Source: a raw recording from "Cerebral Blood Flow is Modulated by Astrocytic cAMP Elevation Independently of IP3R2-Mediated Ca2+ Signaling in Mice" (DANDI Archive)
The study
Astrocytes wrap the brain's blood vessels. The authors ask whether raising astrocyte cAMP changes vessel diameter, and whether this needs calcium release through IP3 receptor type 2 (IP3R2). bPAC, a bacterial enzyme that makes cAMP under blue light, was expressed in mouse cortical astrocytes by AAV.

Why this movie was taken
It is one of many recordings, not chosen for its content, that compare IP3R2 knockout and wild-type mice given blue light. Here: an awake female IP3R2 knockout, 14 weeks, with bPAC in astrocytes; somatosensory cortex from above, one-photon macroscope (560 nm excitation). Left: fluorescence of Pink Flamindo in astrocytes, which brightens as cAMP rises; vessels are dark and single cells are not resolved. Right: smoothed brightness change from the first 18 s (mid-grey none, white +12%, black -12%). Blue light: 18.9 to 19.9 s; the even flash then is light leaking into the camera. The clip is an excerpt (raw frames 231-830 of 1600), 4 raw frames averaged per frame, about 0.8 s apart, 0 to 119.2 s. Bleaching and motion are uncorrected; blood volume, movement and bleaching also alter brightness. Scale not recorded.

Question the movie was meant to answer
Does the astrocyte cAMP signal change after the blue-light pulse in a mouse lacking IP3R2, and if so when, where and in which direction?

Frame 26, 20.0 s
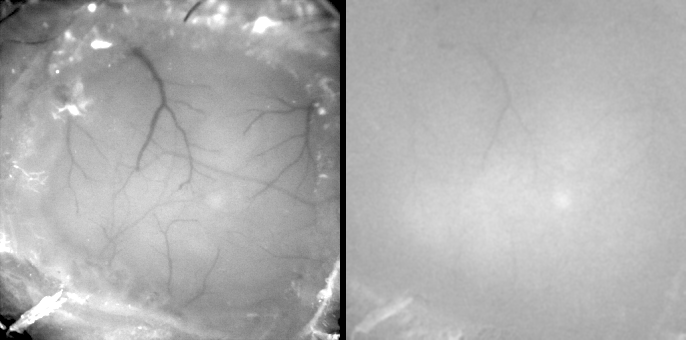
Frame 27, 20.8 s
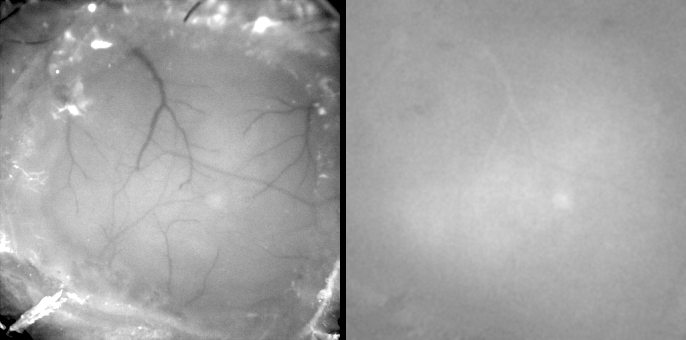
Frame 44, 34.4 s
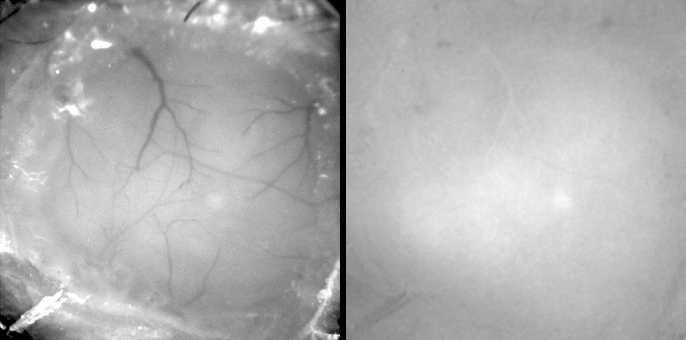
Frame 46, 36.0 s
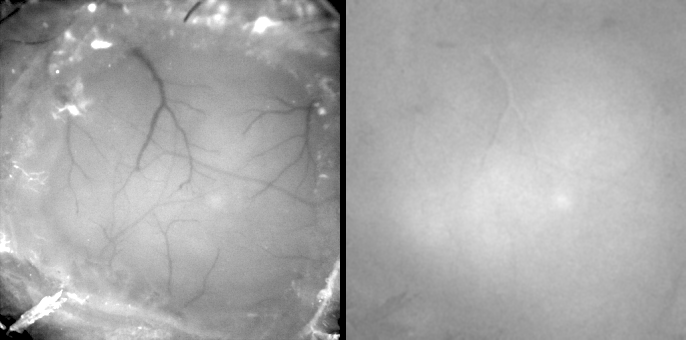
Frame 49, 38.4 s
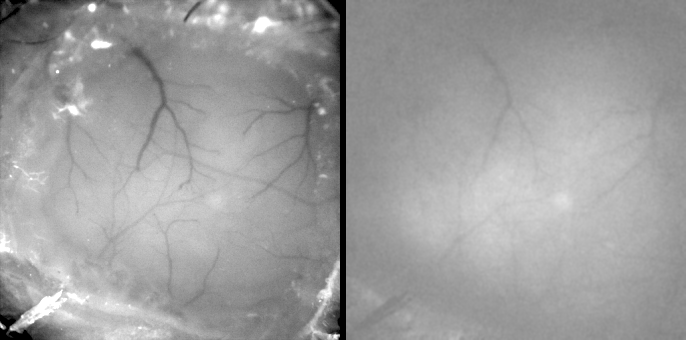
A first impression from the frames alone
The round focus plateaus and then fades late, out of step with the tissue around it. Seen: the focus reaches its full excess in the first frame after the pulse. It keeps roughly the same excess (about 1.3 to 1.5 points in the notes) while the surrounding patch loses most of its signal, then fades only between about 70 and 97 s. Known: a sensor near saturation holds a plateau until its ligand falls into the working range. Inference: astrocytes here may make so much cAMP, from high bPAC expression or the highest light dose, that Pink Flamindo stays saturated for tens of seconds. In that case the sensor would under-report both the peak and the duration of cAMP at high-expression sites. Slow local sensor photoactivation or a long-lived heating or injection-site effect are alternatives, although a simple photoproduct should decay from the start.

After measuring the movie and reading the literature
A bright astrocyte spot holds, shrinks, then fades
In both recordings of one mouse, a small round spot of astrocytes stayed brighter than its surroundings by a steady amount for about 40 seconds after a one-second blue-light pulse, then shrank from its edge inward and faded, a pattern that fits a cAMP sensor that was locally full, although the cause was not tested.

The decisive tests of cause could not be run: no recording with a known different pulse energy, no mouse with sensor but no bPAC, and no expression map was offered. What follows is one focus in one mouse, seen in 2 of 2 recordings and in 0 of 4 other mice.

A one-second blue pulse makes bPAC-bearing astrocytes produce cAMP, reported by Pink Flamindo. The whole patch brightens and a small focus brightens more. Its excess over a surrounding ring is about 2 points until about 60 s, with almost no slope, while the ring falls from about 7.6% to 2.6%; it then fades by about 100 s. Random positions do not give this. Total brightness at the focus does fall; only the excess is flat.

The end of the plateau has a shape. The spot narrows, and its edge falls about 14 s before its centre. Fixed-shape spots injected at 25 other places in each recording never gave such a lag, so neither the ring subtraction nor uneven background makes it. Averaging four raw frames (0.8 s) is too fine to create a 40 s plateau or 9 s fall. The fixed excerpt cannot create it either, though it ends too soon to fix the final baseline. One-photon projection mixes depths and cells, so a wide sigmoid may hide sharper single-cell falls. Clipping did distort the change panel in the replicate, so fluorescence was used.

A graded source read through a saturated sensor predicts these features; heat, diffusion and a simple photoproduct do not. That it is cAMP, that the sensor is full, and that bPAC is higher there remain inference.

Several measurements go against a tidy account. First-order clearance would need an implausible 1,200-2,000 times the sensor Kd, yet capacity-limited fits are worse. Amplitude predicts duration weakly in all six movies. The replicate has a higher plateau without a longer one. The edge retreats sooner on the right than the left, while half-time across the field lengthens toward the right in every movie; a light-dose gradient is not excluded. Baseline is only 3-5% brighter at the focus.

Sensor limits and dose-dependent duration with bPAC are known: the nearest opened paper shows duration depending on light in HeLa cells and gives Kd and Hill coefficient. The source paper could not be found. What is left is one in vivo example, useful as a caution about reading peak and duration from averaged traces.

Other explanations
1. Locally slower breakdown or longer synthesis, rather than more cAMP (about 0.2, overlapping the saturation reading): it also delays the fall and still needs a saturated sensor for flatness. Similar fall widths at focus and ring (9.1 and 9.3 s) argue only mildly against it.

2. Blue-light hot spot or dose gradient (about 0.1): three other mice have no excess at that pixel, and the leak map shows none at the focus (-0.10 and -0.27 relative to ring), but the leak estimate is contaminated by the rising response. In all 6 movies half-time lengthens toward image right (rho 0.64-0.89), so instrument dose is not excluded at large scale. Inside the focus the lag runs the other way, with the left half lasting longer.

3. Sensor photoactivation (about 0.04): should decay from the start with fixed shape. RdLight1 photoactivation decays in 0.4-0.5 s, and blue light did little to Pink Flamindo alone. No sensor-only mouse was available.

4. pH change (about 0.06): Pink Flamindo brightens as pH rises. Not testable here.

5. Heating or diffusion (about 0.02): should widen; the spot narrows.

6. Blood volume, motion or bleaching (about 0.03): largely shared with the ring; shift <=0.06 px. Excess drifts slightly below zero at the end (-0.2, replicate about -0.4), so some uncorrected drift remains.

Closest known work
Nearest opened: PMC5544736. Same sensor with bPAC; amplitude and duration depend on blue-light duration; Kd 7.2 uM, Hill about 1. Differs: HeLa cells, and no local plateau with an inward-moving end in the passages read. What is left as new: one in vivo example, in one mouse, of a spot whose excess stays flat and then retreats from its edge.

PMC8522238 (opened): bPAC and PACmn; longer pulses give larger and longer cAMP currents; bPAC overwhelms phosphodiesterases in oocyte extract; neuronal half-times 6.4 and 10 s. Differs: channel readout, no in vivo map.

PMC3831346 (opened): striatal slices; maximum defined by saturated sensor; decay mostly governed by phosphodiesterases. Differs: forskolin pulses, no spatial front.

PMC11095934 (opened): sub-second blue-light photoactivation of RdLight1; used as a rival.

PMC4298566 (opened): no match for the terms sought.

PMC6981284 (abstract opening only): astrocyte calcium and cAMP in behaving mice.

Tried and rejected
Single exponential. Right-panel measurement of the replicate: clipping produced a false dip and false widening. Amplitude as a general predictor of half-time: weak, nearly absent in rec_16130315. Leak brightness as a dose map: rho 0.04 to 0.82, inconsistent and contaminated. Michaelis-Menten: free fit degenerate with first-order clearance; fits at 300 and 1000 x Kd failed numerically. In a check a late/early sigma cut-off of 0.6 was too strict to be a fair test (real ratios 0.74 and 0.68), so I compare with the injected quartiles instead. The first maps came out empty and were redone.

